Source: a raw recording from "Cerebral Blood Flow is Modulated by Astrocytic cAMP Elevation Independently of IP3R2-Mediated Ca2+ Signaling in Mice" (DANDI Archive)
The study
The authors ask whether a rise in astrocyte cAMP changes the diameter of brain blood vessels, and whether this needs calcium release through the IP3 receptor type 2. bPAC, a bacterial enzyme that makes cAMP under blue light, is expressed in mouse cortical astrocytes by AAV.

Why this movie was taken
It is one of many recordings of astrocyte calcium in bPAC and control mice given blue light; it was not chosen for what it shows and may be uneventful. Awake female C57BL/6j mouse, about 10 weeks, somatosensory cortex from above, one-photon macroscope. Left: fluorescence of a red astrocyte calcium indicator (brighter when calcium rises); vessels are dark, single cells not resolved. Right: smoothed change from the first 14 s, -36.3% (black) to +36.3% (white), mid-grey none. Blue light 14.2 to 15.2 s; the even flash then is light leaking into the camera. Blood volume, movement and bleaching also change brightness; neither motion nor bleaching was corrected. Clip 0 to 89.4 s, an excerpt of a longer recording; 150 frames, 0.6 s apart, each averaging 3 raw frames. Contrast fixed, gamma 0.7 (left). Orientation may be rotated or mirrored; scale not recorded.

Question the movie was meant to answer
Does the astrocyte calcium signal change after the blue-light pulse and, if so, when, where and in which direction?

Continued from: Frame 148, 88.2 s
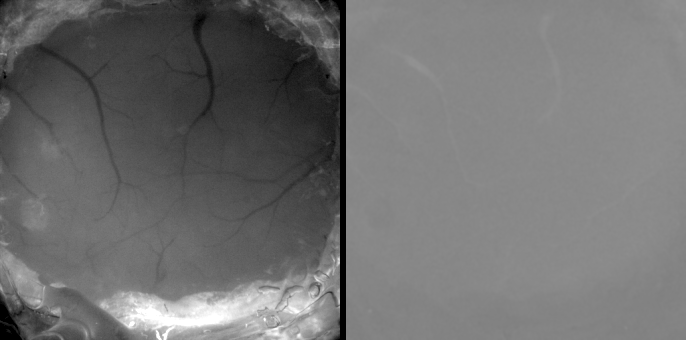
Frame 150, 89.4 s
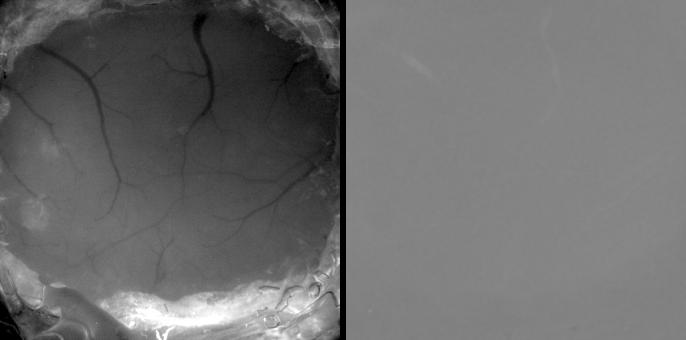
Astrocyte calcium probably falls back again as this late swing ends: the tissue dims at 88.8 s and again at 89.4 s, leaving the pooled signal only about 1% above baseline on both flanks, with no travelling front. Most pial vessel lines fade alongside it, so these vessels may be refilling and absorbing more tissue light, and calcium's share of the dimming stays uncertain. The upper stretch of the stronger-flank vessel again keeps its bright line and remains about a tenth narrower than at rest, a lasting local constriction that began to drift in before the pulse; the other vessels keep their widths within a few percent.

Across the clip, the clearest answer is a large, nearly synchronous rise around the blue pulse, stronger on one flank, which mostly decays within about 6 s. The later swings recur without light and resemble arousal or blood-volume changes. A control mouse given the same pulse rose only about a third as much and later, which favours a bPAC-dependent calcium response here. One control animal cannot exclude a contribution from direct light effects or from arousal that may have begun beforehand.

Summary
Cortical astrocytes raise calcium mainly by releasing it from internal stores and lower it with pumps. Here, blue light should also make cAMP in bPAC-expressing cells. The astrocyte signal stayed within about 1-2% until 12.6 s, then rose roughly 3% before the pulse. Light leak dominated at 14.4 s, but by 15.0 s the stronger flank and mid-cortex had brightened further. The signal peaked near 16.2 s, after light-off, at roughly 20% on one flank, 30% in mid-cortex and above the 36.3% ceiling on the other. It fell from 16.8 s, each region losing half its rise by about 18.2 s, held a shelf near 7% in mid-cortex from 20.4 to 26.4 s, then stepped lower. Smaller swings peaked near 33.6, 45.6-48, 58-61, 72.6 and 85.8 s without light, often with pial vessel lines changing too, which suggests arousal and blood volume. At 89.4 s the tissue was about 1% above baseline. Most vessels kept their width; one short pial stretch narrowed by about a tenth.

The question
Mostly answered. The signal increases around the pulse, across nearly all exposed cortex and most strongly on one flank. Frames at 16.2-16.8 s are the best evidence, because the leak has ended while the tissue is at or near its peak. The bone rim drops only a little then, probably because it carries scattered tissue light. The frame at 20.4 s shows most of the rise gone, 51.0 s a small residue, and 89.4 s near-baseline. No sustained decrease follows. The exact onset is hidden by the flash and by the climb that began at 12.6 s, and the peak is clipped on the stronger flank. A control mouse given the same pulse gained only about 10%, peaking at 17.4 s, whereas two further recordings of this mouse and two other bPAC mice gained roughly 33-60% over their pre-pulse level. R-GECO1 photoactivation decays with a half-life of about 1 s or less (PMC3586699), so it explains the later plateau poorly if this indicator behaves alike. A bPAC-dependent calcium rise is therefore the likeliest main cause, but one control animal cannot fix the share of light, arousal or blood.

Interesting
1. The signal rises before the pulse and swings repeatedly long afterwards; the control mouse swings by similar amounts, so bPAC is not needed. Recurring noradrenaline release during arousal could explain this; I am fairly confident the swings are spontaneous, less so that they are calcium. Pupil and movement tracking, a noradrenaline sensor, an alpha-1 blocker and haemoglobin reflectance imaging would test it.

2. The flank difference is large after light, nearly twofold or more, but small in later swings and absent at 85.8 s. It recurs in two other recordings of the same mouse. Local bPAC level or light dose may set the response, rather than general astrocyte excitability. The difference is clear, its cause uncertain. Mapping bPAC and indicator in tissue sections, measuring the light profile and repeating in bPAC-negative mice would help.

3. One upper stretch of the stronger-flank pial vessel narrows gradually by about a tenth and stays narrow, while other vessels keep their widths and show only brief dark or bright lines. The narrowing began to drift in before the pulse, and the same stretch widened slightly in another recording of this mouse, so slow local vessel tone is likelier than a cAMP effect. Confidence in the narrowing is moderate, in its cause low. Two-photon diameter measurements with labelled plasma would decide.

